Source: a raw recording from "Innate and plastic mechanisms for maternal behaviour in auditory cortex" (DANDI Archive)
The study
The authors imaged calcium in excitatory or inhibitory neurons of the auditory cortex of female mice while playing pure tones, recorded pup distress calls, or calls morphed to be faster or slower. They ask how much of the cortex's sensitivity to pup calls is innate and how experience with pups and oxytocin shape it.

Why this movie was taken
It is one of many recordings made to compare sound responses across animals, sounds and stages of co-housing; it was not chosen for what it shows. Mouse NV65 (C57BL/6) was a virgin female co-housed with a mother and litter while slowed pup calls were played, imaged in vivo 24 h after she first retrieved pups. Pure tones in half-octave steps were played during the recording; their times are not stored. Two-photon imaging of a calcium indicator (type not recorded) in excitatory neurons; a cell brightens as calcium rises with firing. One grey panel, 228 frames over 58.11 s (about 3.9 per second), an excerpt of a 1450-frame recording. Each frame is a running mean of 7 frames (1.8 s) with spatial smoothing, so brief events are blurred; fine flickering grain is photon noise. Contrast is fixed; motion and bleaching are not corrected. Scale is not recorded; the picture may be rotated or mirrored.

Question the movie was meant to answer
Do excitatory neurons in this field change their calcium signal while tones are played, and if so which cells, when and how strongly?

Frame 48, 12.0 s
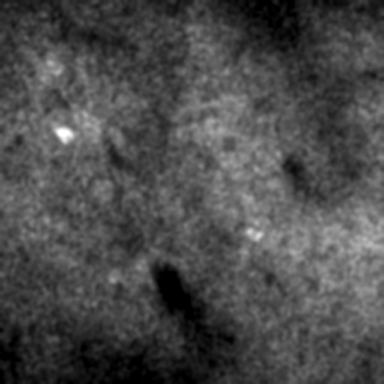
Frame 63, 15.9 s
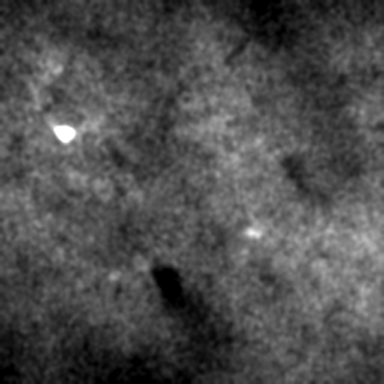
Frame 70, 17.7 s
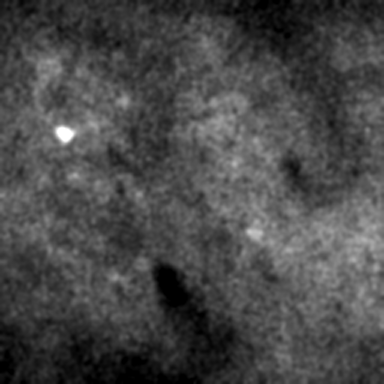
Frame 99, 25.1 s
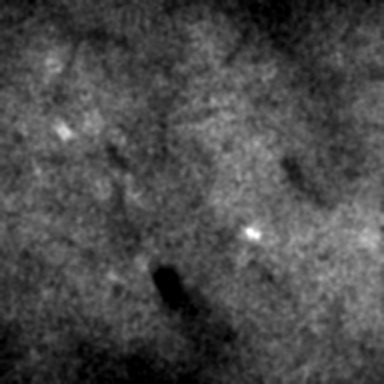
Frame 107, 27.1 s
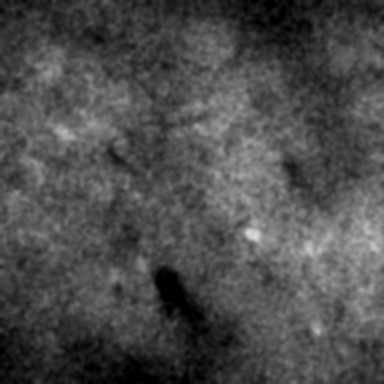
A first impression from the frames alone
One excitatory neuron dominates a quiet field with irregular, seconds-long calcium rounds. Seen: it reaches the top of the display range around 10-12, 14.6-18, 20-22, 35-37, 42-47 and 50-54 s. Between rounds it drains, almost to the neuropil near 27-30 s and again at 58 s, while the field-wide neuropil swings only a few percent. Spacing is uneven, with a long weak stretch from about 23 to 33 s. Known: auditory cortical tone responses in mice are usually brief and sparse. Inference: rounds lasting several seconds need repeated spiking or a plateau-like state rather than one spike burst per tone. The earlier notes report alternation between near-silence and saturating rounds in this neuron during pup calls too. This suggests an intrinsic or state-driven rhythm, broad responsiveness, or an unhealthy cell.

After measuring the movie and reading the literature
One busy auditory neuron, ordinary pulse lengths
One excitatory neuron in a mouse's hearing cortex brightens unevenly, but once display clipping is removed its bright spells are about as long as those of many other cells, and nothing shows that it has its own rhythm.

First, what could not be tested or came out against. Sound times, spikes, behaviour, indicator type and the unaveraged recording are missing, so tone locking, intrinsic rhythm and arousal cannot be decided. The claim of unusual seconds-long rounds did not hold up: after one unclipped fit to every cell, this neuron's runs above half height last 2.6, 0.5, 2.6 and 3.1 s, and 5 of 11 cells in the movie, 43 of 83 across six movies, have a run at least as long as 3.1 s. An earlier measure gave 3.1-4.4 s against 1.5-2.9 s for six other cells, so the answer depends on method.

What is seen: the neuron brightens unevenly, with three large peaks and four about half as high or less in 58 s, a weak stretch at about 23-33 s and a low end. Sideways motion and field sharpness do not explain it. It does not drain to its surroundings, and the field has ten other changing spots.

Could processing have made the pattern? Not the brightening itself, but its shape largely yes. Clipping flattens unequal peaks. The 1.8 s mean turns one impulse into 2.1-3.4 s for decay constants of 1-3 s. The excerpt of 234 of 1450 raw frames cannot show how typical these minutes are; it covers one.

The most consistent positive result is small. A neighbour about 45 pixels away co-varies with the cell here (r=0.73) and at the matching place in the pup-call movie (r=0.58), 2 of 2 movies of one field in one mouse; yet 9 of 10 other spots here show no clear link. Shared input is the likely reading, its source untested. In that sibling movie the cell is a ring that fades into background, which argues against an overfilled sick cell, and its long train splits into pulses of 2.6-2.8 s.

Sound may contribute. Rise times lean to the inferred neuropil phase (p=0.01 to 0.13), but weighted locking fails (p=0.50) and in the pup-call movie the cell is nearly opposite the neuropil.

A few cells carrying much of the activity is established in awake rat auditory cortex (PMC2214813), and sparse bursting cells are known in trained mice (PMC7459331). The source paper could not be opened. This is an ordinary active cell with display and averaging effects; nothing here is new enough to pursue alone.

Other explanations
1. Tone-driven rounds, about 30% as a contributing cause. The needed test, alignment to tone onsets, cannot be run: no sound times. Substitute tests mostly came out against: amplitude-weighted locking at 5.12 s p=0.50; this movie's neuropil at 5.12 s p=0.05 and better at 6.2 s; other cells pooled p=0.20. In the pup-call movie this cell's phase (3.99 s) is nearly opposite the neuropil's (1.77 s), p=0.31. For: rise times lean to this movie's neuropil phase, p=0.01 to 0.13 by threshold and null, exploratory.
2. Intrinsic rhythm or plateau, about 7%. Needs spikes or sound-free periods, neither available. Against: uneven spacing, a co-active neighbour in 2 of 2 movies, ordinary unclipped lengths, and a 12.8 s train in the sibling movie that falls into separate pulses of 2.6-2.8 s.
3. Movement or arousal, about 20%, may overlap with the main reading. No behaviour record. Against: no match to field brightness (r=-0.19, p=0.37).
4. Unhealthy overfilled cell, about 5%. Against: ring with darker centre at frames 35 and 150 of rec_15981175, faded into background at 100 and 175. In the main movie the nucleus cannot be judged.
5. Axial motion, about 3%. Against: the motion and sharpness checks. Not fully excluded: field correlation between bright and dim frames is 0.917, below the 0.996 split-half; no axial record.

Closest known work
PMC2214813 (opened, passages): awake rat auditory cortex, cell-attached. Lognormal rates, about 16% of neurons give 50% of spikes, some tones evoke sustained firing. Same: few cells dominate. Different: rat, spikes, known 100 ms tones, and its very responsive cells may be interneurons.
PMC7459331 (opened, passages): trained mice, about 5% of layer 2/3 cells burst strongly to the learned sound. Same: sparse large signals. Different: sound-timed bursts confirmed by spike recording.
PMC8387235 (opened, passages): co-housed virgins; no matching single-cell result in those passages.
PMC4978722, PMC10749876: search only, not opened.
Left as new: nothing established beyond one more example cell.

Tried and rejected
My first draft leaned on this cell's rounds being longer than other cells' transients; the all-cell unclipped fit did not support it. It also listed long runs in four movies from clipped traces, now replaced by unclipped counts. Spike-like deconvolution was uninformative (overcomplete). A 5.1 s cycle is not established here. First registration call failed and was redone. Some searches gave nothing closer.

